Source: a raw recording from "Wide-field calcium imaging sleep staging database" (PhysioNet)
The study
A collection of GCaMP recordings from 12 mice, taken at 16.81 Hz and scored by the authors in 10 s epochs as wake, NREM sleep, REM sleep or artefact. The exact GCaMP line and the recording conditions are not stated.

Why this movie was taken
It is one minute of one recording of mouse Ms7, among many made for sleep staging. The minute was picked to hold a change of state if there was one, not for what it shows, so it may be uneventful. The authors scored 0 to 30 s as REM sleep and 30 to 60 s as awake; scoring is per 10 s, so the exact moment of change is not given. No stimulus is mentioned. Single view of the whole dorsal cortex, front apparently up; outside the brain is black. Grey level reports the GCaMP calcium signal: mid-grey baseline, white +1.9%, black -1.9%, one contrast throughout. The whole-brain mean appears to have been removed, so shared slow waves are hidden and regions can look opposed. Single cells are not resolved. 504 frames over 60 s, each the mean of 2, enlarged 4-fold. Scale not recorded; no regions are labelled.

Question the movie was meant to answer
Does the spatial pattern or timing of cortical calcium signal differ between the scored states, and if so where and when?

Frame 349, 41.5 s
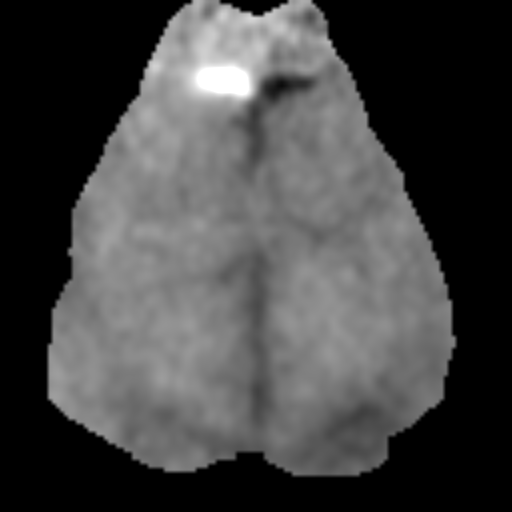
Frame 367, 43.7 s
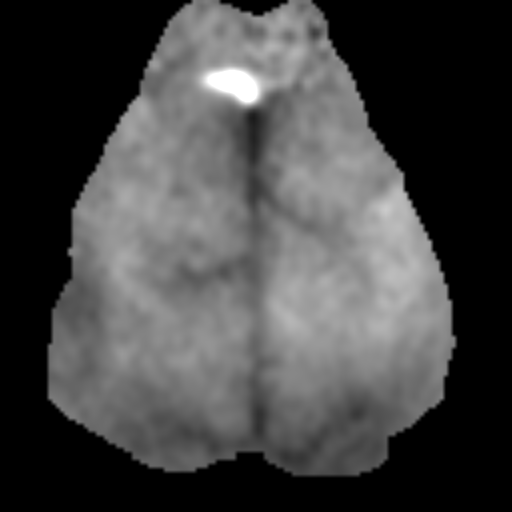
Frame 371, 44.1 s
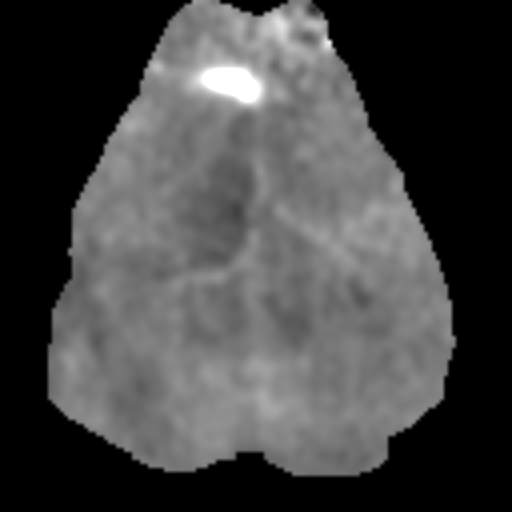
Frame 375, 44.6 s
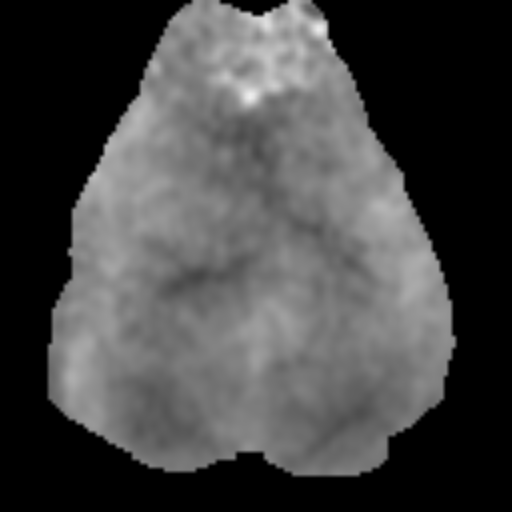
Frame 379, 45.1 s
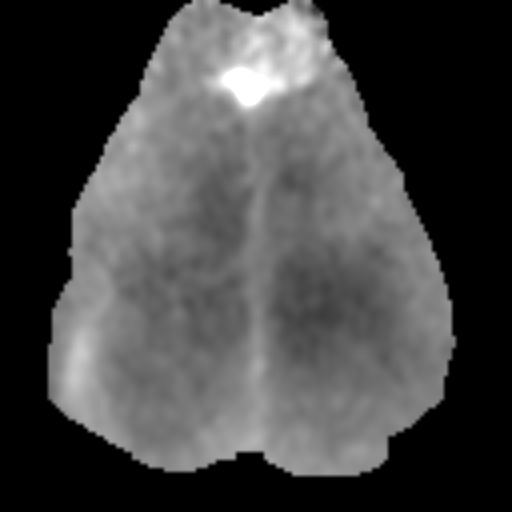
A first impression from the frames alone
The hemisphere that surges first also dips first and deepest, roughly in the same place. Seen: at 42.7 and 43.7 s one hemisphere's central and lateral cortex is raised (notes: up to about 0.75% laterally). At 45.1 s the darkest patch on the brain lies in the central cortex of that same hemisphere, and by 46-48 s the dip is bilateral and sustained. Notes 14-15 report the asymmetric dip but do not link its side to the side of the surge. Established: hyperaemia follows neural activation by about a second and absorbs excitation and emission light. Inference: a matched rise then fall at a lag of one to two seconds is what a calcium surge followed by uncorrected functional hyperaemia would produce. Fast swings at 44.1-44.6 s lie between the two, and mean removal may exaggerate both.

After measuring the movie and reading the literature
Cortical surge and later dip are poorly matched
In one awakening of one mouse, one side of the cortex brightened for about two seconds and then both sides darkened to almost the same depth, including the side that had barely brightened, so the lasting dip does not look like a local after-effect of the surge.

No blood channel and no global mean come with this movie, so no cause could be tested. What could be tested is whether surge and dip match in side, order, depth and place, in one awakening.

About 12 s into scored wake, the image-right hemisphere brightens. At 43.8 s its central cortex is +0.63% and the left's +0.15%; the strongest brightening is lateral, +0.83%. At 45.0 s the darkest cortex is right-central, and from about 46 s both sides are dark until about 48.6 s. The first reader read this as delayed blood absorption where the surge had been.

The episodes are real; the match is poor. Both sides first fall together at 44.3 s, and the left settles into its dip sooner (44.9 s against 45.6 s). Measured from just before the surge, the medial-central plateau is -0.65% right and -0.69% left, after surges of 0.63% and 0.08%. Over 12 choices of region, the sustained right excess is never more than 0.08%. The strongest surge and dip pixels do not overlap.

Against this reading, in wide regions the right is darker by up to 0.21% for about half a second near 45.8 s, the direction expected of a local blood response. A minor local part is therefore possible. An injected local dip of full surge gain gave about -0.15%, nearly gone by 47.3 s: the right size for that brief excess, too small and short for the plateau. A quarter of that gain would have been missed. The first fall, 0.9% in 0.36 s, is too fast for blood.

The sustained dip resembles a pattern this mouse shows elsewhere: centre against midline and rim. In Ms7_fc7 that pattern dips at the change to wake with no surge before it. Its map explains 46-64% of the dip here; the surge map alone explains 5-15% and adds about 1%. The main pattern of the REM half alone correlates +0.71 with the surge and about -0.7 with the dip, so both are largely opposite phases of one existing pattern. Mean removal could by itself produce that opposition. My inference is a shared swing; calcium, blood and movement remain open.

It does not repeat. None of 5 opened movies showed a side-matched pair. Of 11 lopsided transients in four Ms7 movies, two were followed by same-side undershoot. In fc6 waking brightens the centre instead.

Nearest known: raw GCaMP that rises then falls through blood absorption (PMC5648115). The record has no paper. Reflectance, the global mean and more awakenings would settle the rest.

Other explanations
A. Uncorrected local hyperaemia (first reader's). For: sign; order; short right excess at 45-46 s, up to 0.21 in wide regions; central antisymmetric map weakly negative after the surge (-0.16 to -0.33), below the 2.5% point of other windows (-0.05). Against: fall of 0.92 in 0.36 s, too fast for blood; sustained dip nearly equal on the side without a surge; no overlap of foci; a full-gain injected local dip, peaking at 1.5 s, gives about -0.15% and is nearly gone by 47.3 s, against a plateau of -0.65%; fc7 dips with no surge. As cause of the sustained dip about 0.07; as a minor part at 44.9-46 s about 0.25. The control would miss a gain of 0.25.
B. Brain-wide, arousal-related blood or movement change, as physical cause of the shared swing. For: bilateral, slow, vessels and midline change with it. Against: opposite sign in fc6; published blood volume is higher in REM than awake, which would tend to brighten cortex on waking. Untested here; about 0.35.
C. Real drop of central calcium, or rise at the rim, after waking. Not excluded; untested; about 0.3.
D. Resting right-left offset. Explains the dark right patch in the medial region, not the wide ones.
(B and C are physical causes within the best explanation; the probabilities are not additive with it.)

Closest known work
Nearest opened: PMC5648115 (passages). Widefield GCaMP6 with haemodynamics at 16.8 Hz: during paw stimulation raw fluorescence rises then rapidly falls from increased blood absorption; ratiometric correction removes the fall; the global signal is regressed from every pixel for connectivity and activation analyses. Same: the proposed mechanism, and possibly the processing. Differs: evoked, anaesthetised, haemoglobin measured. Nothing new is left of the mechanism; the only part left is the one-sided surge before a two-sided dip on waking, seen once.
PMC7758068 (opened, passages): blood volume and arteriole diameter larger in NREM and REM than awake. Differs: no calcium map.
PMC12119086 (opened, passages): GFP fluorescence follows vessel diameter, unevenly over cortex, with amounts comparable to activity sensors. Differs: no sleep.
PMC9653484 (opened, passages): cortex-wide calcium in sleep with global signal removed; occipital dominance in REM. No surge-dip pair in the passages read.
PMC5003860: not opened (abstract).

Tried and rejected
1. Whole-map surge-dip correlation (-0.57) as proof of matching: rejected; one recurring centre/rim pattern makes any up and down phase anticorrelated.
2. Antisymmetric correlation -0.42 to -0.46: includes the bright left margin; in central cortex -0.16 to -0.26. R-L is unaffected by plain mean subtraction (not by per-pixel regression).
3. Negative autocorrelation at 1.5-2 s: follows from the 5 s high-pass.
4. My own 50-60 s template (r 0.90): not independent of the event, so replaced by the fc7 map and by patterns from 0-30 and 0-41 s.
5. My first statement that the right excess is no larger than REM's offset: holds for the medial region only; narrowed after testing 12 regions.
6. Duplicate or spliced frames: none.
7. Positive control: full-gain injection moves central r from -0.19 to -0.53 and R-L by about -0.2 at 44.85-45.2 s; gain 0.25 would not be seen.
8. First trace plots used every second frame; repeated with all.
Excerpting: one minute and one awakening. Averaging two frames cannot create the 0.3-2 s timing. Mean removal can create the opposed maps.

